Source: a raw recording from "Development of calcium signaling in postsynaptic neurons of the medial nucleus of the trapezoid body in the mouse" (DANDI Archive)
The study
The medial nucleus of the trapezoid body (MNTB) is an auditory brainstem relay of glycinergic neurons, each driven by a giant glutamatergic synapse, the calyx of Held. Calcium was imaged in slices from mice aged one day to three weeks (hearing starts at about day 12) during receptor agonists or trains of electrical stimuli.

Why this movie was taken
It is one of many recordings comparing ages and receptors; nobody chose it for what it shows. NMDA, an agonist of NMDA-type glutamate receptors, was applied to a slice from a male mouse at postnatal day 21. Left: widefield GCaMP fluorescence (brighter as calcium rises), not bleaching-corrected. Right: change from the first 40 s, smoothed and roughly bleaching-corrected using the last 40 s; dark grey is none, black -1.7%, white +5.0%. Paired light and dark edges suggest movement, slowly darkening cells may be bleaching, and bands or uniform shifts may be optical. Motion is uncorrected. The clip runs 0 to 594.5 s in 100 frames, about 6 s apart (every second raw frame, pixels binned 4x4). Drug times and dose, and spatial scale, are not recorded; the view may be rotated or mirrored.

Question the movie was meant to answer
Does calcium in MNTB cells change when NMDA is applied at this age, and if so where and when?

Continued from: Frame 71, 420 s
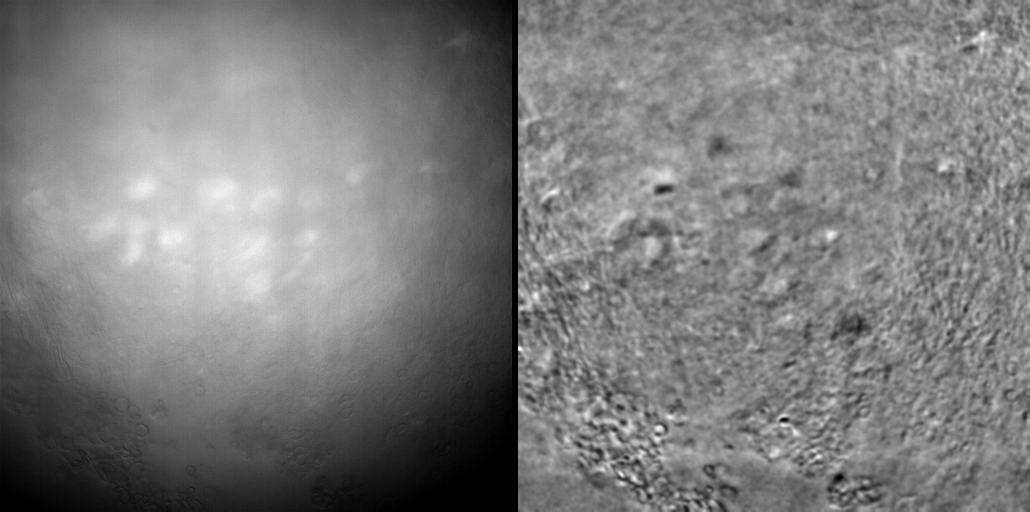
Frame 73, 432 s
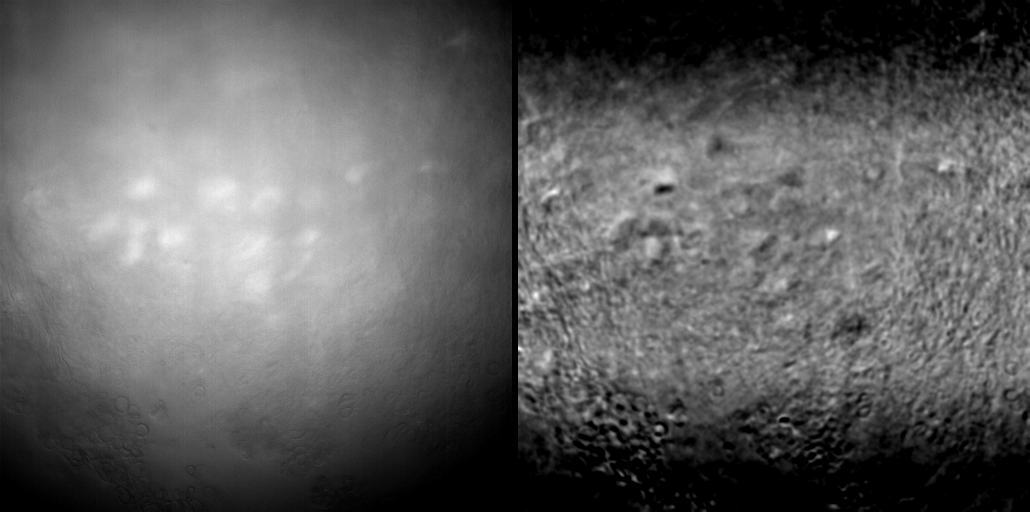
The MNTB somata show no new calcium response between 420 and 432 s. The fairest comparison is 420 with 426 s, when the whole field is evenly readable: the cluster cells and oval soma keep the same GCaMP contrast and displacement marks, and no cell body brightens. By 432 s the margins darken across cells and background within one frame interval, so this is the optical banding again; the cluster, still inside the readable band, is unchanged.

In other work, mature MNTB neurons have low-threshold potassium currents that limit depolarization, and physiological magnesium blocks their NMDA receptors at the resting potential [PMC5541344]. Together these could keep most cells silent under NMDA and leave voltage-gated calcium channels closed, even though receptors remain. This is a possible reason for the silence of most somata, not something the movie tests.

The separate structure stays equally dark through both optical states, without recovery, consistent with resting calcium.

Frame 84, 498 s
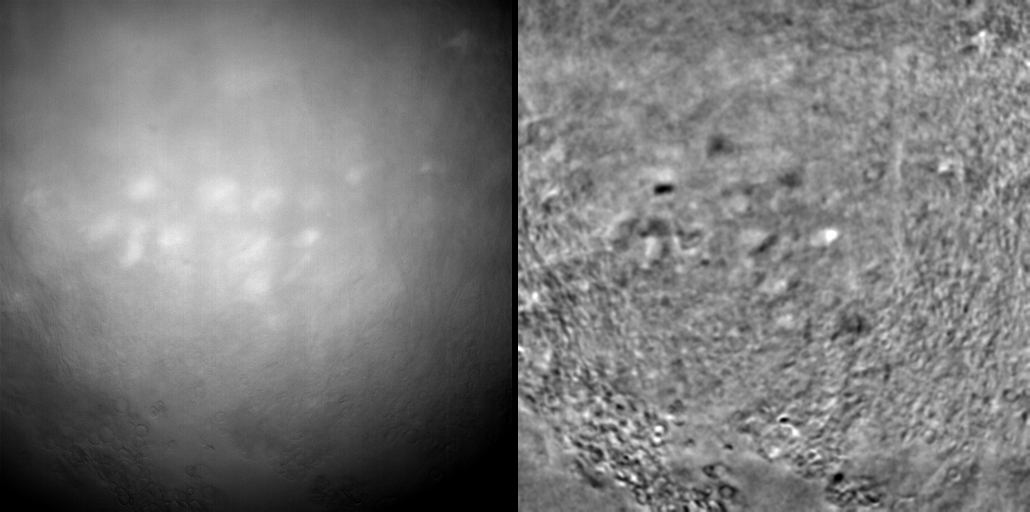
One soma at the edge of the MNTB cluster shows a second credible candidate for a calcium rise. Its light patch had been creeping up since the slice shift of about 250 s, chiefly in its brightest part, as expected of a cell coming into focus. From about 450 s it climbs faster, levelling by 486 to 492 s. In this step the bright core and the dimmer rest of the cell body both gain about a fifth of their excess over the tissue. Banding, displacement or sharper focus would not raise the whole cell in proportion, so my earlier reading of this patch as purely a displacement mark no longer covers its growth.

A rise over about 40 s fits calcium entering faster than pumps and exchangers remove it, through NMDA receptors or voltage-gated channels, or released from stores. Younger slices of this series respond from 150 to 180 s, so a direct, prompt NMDA response is unlikely here; spontaneous activity or declining cell health is as plausible.

The neighbouring somata keep their GCaMP contrast although a light-dark pair elsewhere in the cluster strengthens, so some movement continues. The separate structure stays dark. There is no population response.

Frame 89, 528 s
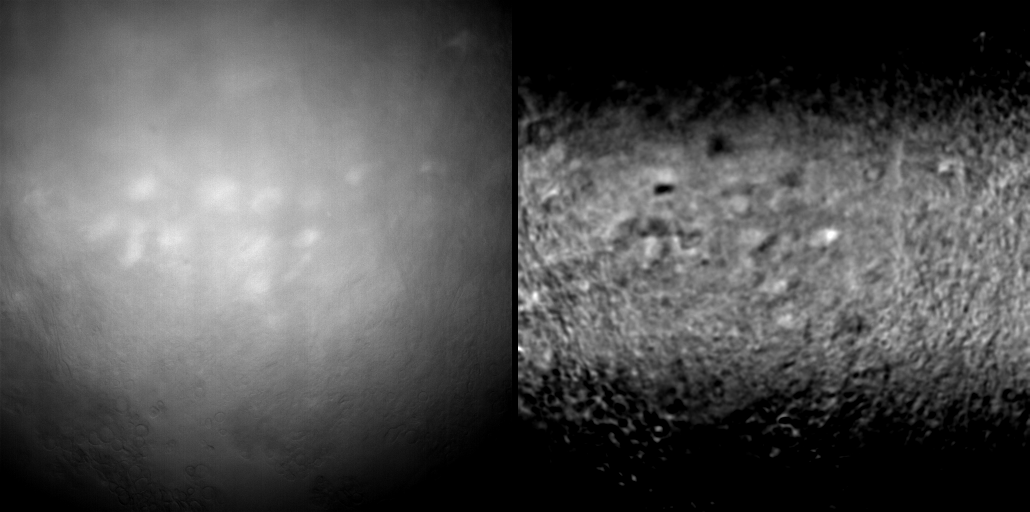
The candidate soma at the edge of the MNTB cluster stays raised for another half minute, but its GCaMP signal has begun to ebb. Against the tissue right beside it, it loses about a quarter of its recent gain between 492 and 528 s. The patch keeps its size and shape, so the dimming at 522 and 528 s is not only the darkening tissue and returning optical banding. Pumps and exchangers slightly outpacing entry would produce it; bleaching could account for a part. The patch's core reaches the map's ceiling, so the map itself hides this early decline.

A rise lasting over half a minute argues against a single brief transient. It fits calcium settling where continued entry, or release from stores, is only slowly overtaken by extrusion.

The neighbouring somata keep their earlier marks without joining in, so there is still no population response to NMDA. The separate structure stays dark, again without recovery.

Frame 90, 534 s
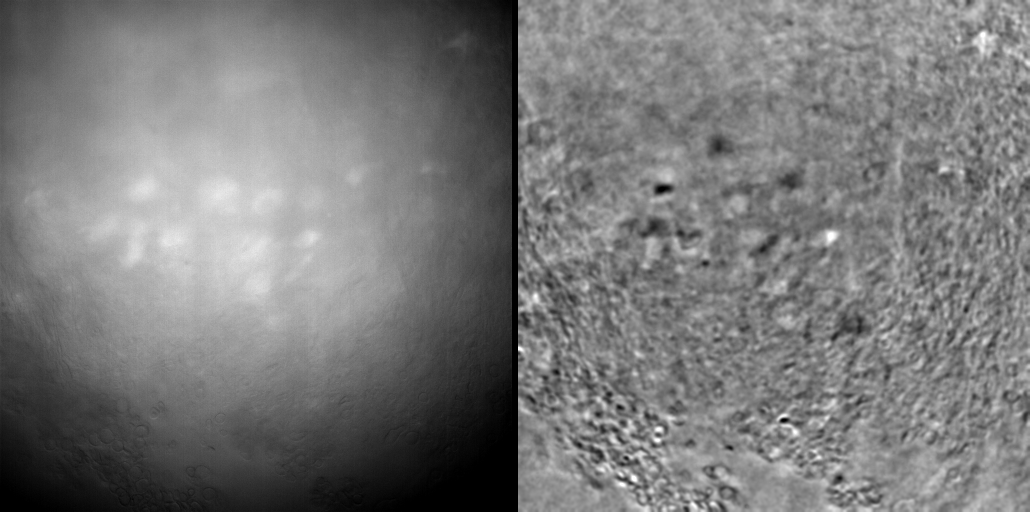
The candidate soma at the edge of the MNTB cluster keeps most of its raised GCaMP signal at 534 s, while the rest of the population stays silent. The optical bands clear within one frame interval and the surrounding tissue falls back near its early level, yet the soma's bright core keeps its size and place. The rest of that cell body looks only faintly lighter than the tissue, but it was always the dimmer part, and its signal has risen in the same proportion as the core. A cytoplasm-wide calcium rise would do this: in a blurred cell over bright tissue, the thicker or better-focused part shows the larger change. The one-sided look is therefore not an argument against calcium, though some refocusing is probably superimposed.

The other cluster somata keep their displacement marks, and the separate structure and the spot above the cluster stay dark. A small branched, labelled structure near the tissue margin, perhaps glial, looks light as the bands lift, but its onset was hidden and movement could explain it.

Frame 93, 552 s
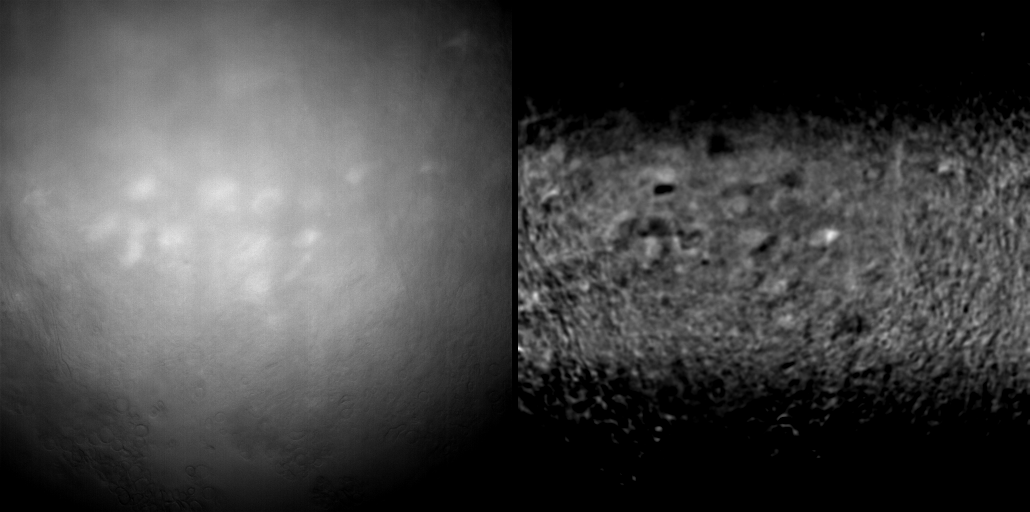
The candidate soma at the edge of the MNTB cluster still holds part of its raised GCaMP signal, more than 80 s after it clearly brightened, and no other cell joins it. By 552 s its core has lost nearly half of the gain made between 444 and 492 s, measured against the tissue beside it, so the dimming is not just the shared darkening. The paler remainder of the cell body ebbs with it, which fits slow calcium extrusion from the whole cell, with some bleaching. Sustained weak entry or declining cell health could explain why it does not fall fully to its earlier level; a lasting change of focus may also contribute.

The other cluster somata keep their light and dark edges as the black margins return at 552 s, so there is still no population response to NMDA. The separate structure stays dark without recovery. The branched structure near the tissue margin stays light through 546 s before the banding hides it, showing no decay that would support a calcium transient.

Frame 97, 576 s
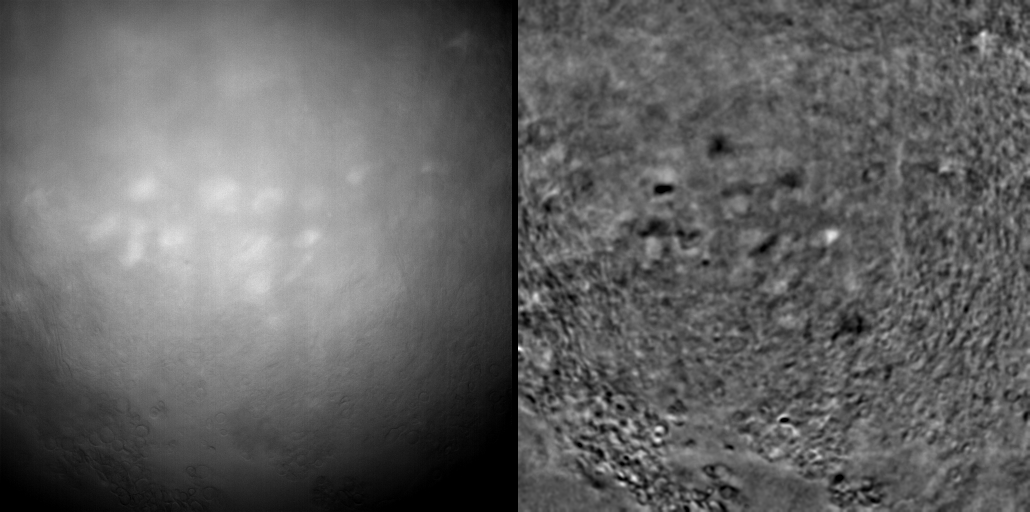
The candidate soma at the edge of the MNTB cluster stops declining and keeps about half of its gained GCaMP signal through 576 s, more than 100 s after it clearly brightened, with no other cell joining it. Its bright core holds its place as the field-wide background dims at 558 to 570 s and lifts at 576 s, and against adjacent tissue it is steady. The paler remainder of the cell body merges with the tissue at that lift, but this is optical. A partial recovery to a new plateau fits calcium held above its earlier level by weak continued entry or poor extrusion; a changed focus could also leave such a residue.

The other somata keep their displacement marks with the whole field readable, so there is still no population response to NMDA. These frames fall within the window used to correct bleaching, which could hide a slow rise shared by the whole tissue.

The separate structure stays dark, looking paler at 576 s only with its surroundings. The branched structure near the margin reappears still light, without decay.

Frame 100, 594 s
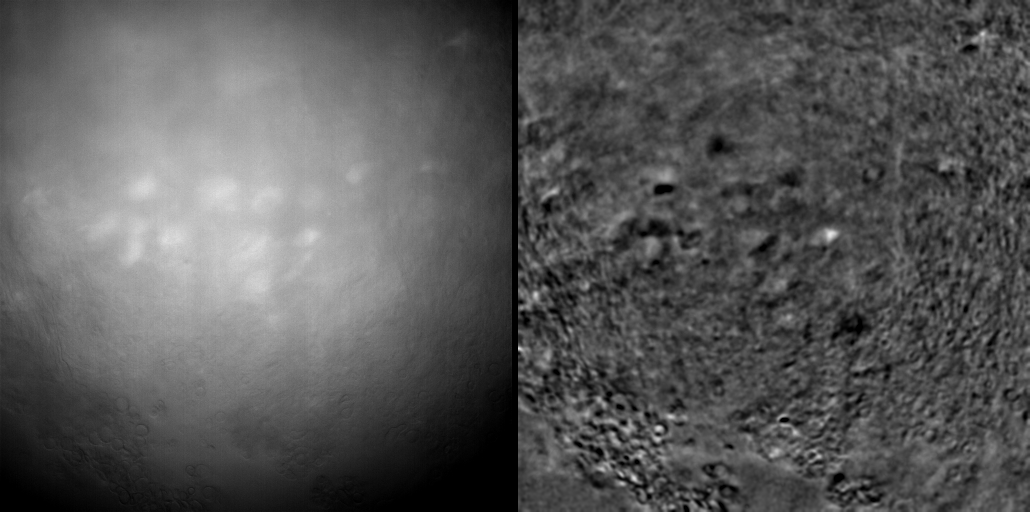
The candidate soma at the edge of the MNTB cluster ends the recording with about half of its gained GCaMP signal remaining, roughly two minutes after it clearly brightened, and no other cell has joined it. The paler remainder of its cell body shows again at 588 and 594 s as the surrounding tissue darkens, so this is not clear evidence of further calcium entry.

Small movements continue: the oval soma's rim darkens on one side at 582 s and then reverts, while the branched structure near the margin gains dark patches at 582 and 594 s. That makes displacement the better reading of the branched structure's lightness. The separate structure stays dark to the end, as a resting cell would.

Overall, the movie shows no population-wide somatic calcium response at P21. One cluster soma rose as a whole from about 200 s, peaked near 264 s and recovered by about 370 s, in the period when younger slices of the series respond; the cluster-edge cell rose much later. This is compatible with the weakened NMDA-receptor signalling known from other work, with a few cells still responsive, but without a drug time it cannot demonstrate it; small, brief or slow shared responses could be missed.

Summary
Each MNTB principal neuron is driven by one calyx of Held and sends out glycinergic inhibition. NMDA can load it with calcium through NMDA receptors if depolarization relieves magnesium block, and through voltage-gated channels; pumps, exchangers and buffers restore rest. In other work NMDA-receptor expression falls with development, but GluN2A/2C receptors remain after hearing onset [PMC5541344].

A separate labelled structure outside the cluster began bright, dimmed mostly by 24 s and never recovered. One soma in the cluster rose as a whole cell from about 198 s, before the slice shifted, peaked near 264 s and returned to its earlier level by about 370 s. The other somata and the oval soma showed no clear rise then. From about 36 s they gained paired light and dark edges, strengthened by an abrupt shift at 240–252 s and a lasting loss of focus. A field-wide optical fall, from 84 s and again from 150 s, put the map at its floor until 252–264 s; banding then varied. A cluster-edge soma crept brighter after the shift, rose faster from about 450 to 490 s, then lost about half of that gain by 552 s. Its neighbours did not join it.

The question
Partly answered. No population-wide calcium response to NMDA is visible at P21. Between 190 and 238 s the tissue fell about 2.5%, whereas one P7 and two P14 slices of the same series rose by 3–8%, beginning at about 150–180 s; two other P21 slices also showed no tissue rise. One soma is a candidate responder: its rise from 198 s falls in that window and spans the cell, but is only about 0.8% of tissue fluorescence by 240 s. The cluster-edge soma, rising at 450–490 s, is probably calcium but too late to be a prompt NMDA response. Drug timing and dose are unrecorded, so neither cell can be tied to NMDA, and small or brief responses could be missed.

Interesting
First, the soma that rose and recovered could mean that a minority of mature neurons keep enough NMDA receptors, or little enough potassium-channel restraint, to respond. Confidence in the rise is high, that it is calcium moderate, that NMDA caused it low to moderate. Repeated application, an NMDA-receptor blocker and low magnesium would test it.

Second, the cluster-edge soma brightened in proportion across its bright and dim parts, then partly recovered. It may reflect spontaneous activity or failing calcium control. Confidence that the late step is calcium is moderate; earlier creeping was probably refocusing. A calcium-insensitive marker and a viability dye would separate these.

Third, the separate structure dimmed while refractile cells beside it stayed sharp and in place, so calcium clearance is favoured over lost focus, with moderate confidence. It could be a neuron or glial cell active when recording began, perhaps in response to illumination. A longer baseline and cell-type markers would test this.

Fourth, the slice jumped at 240–252 s, and three younger slices also jumped at 231–246 s. A shared solution change, perhaps the start of washout, is likely, though unrecorded. Logged perfusion and vehicle-only runs would settle it.

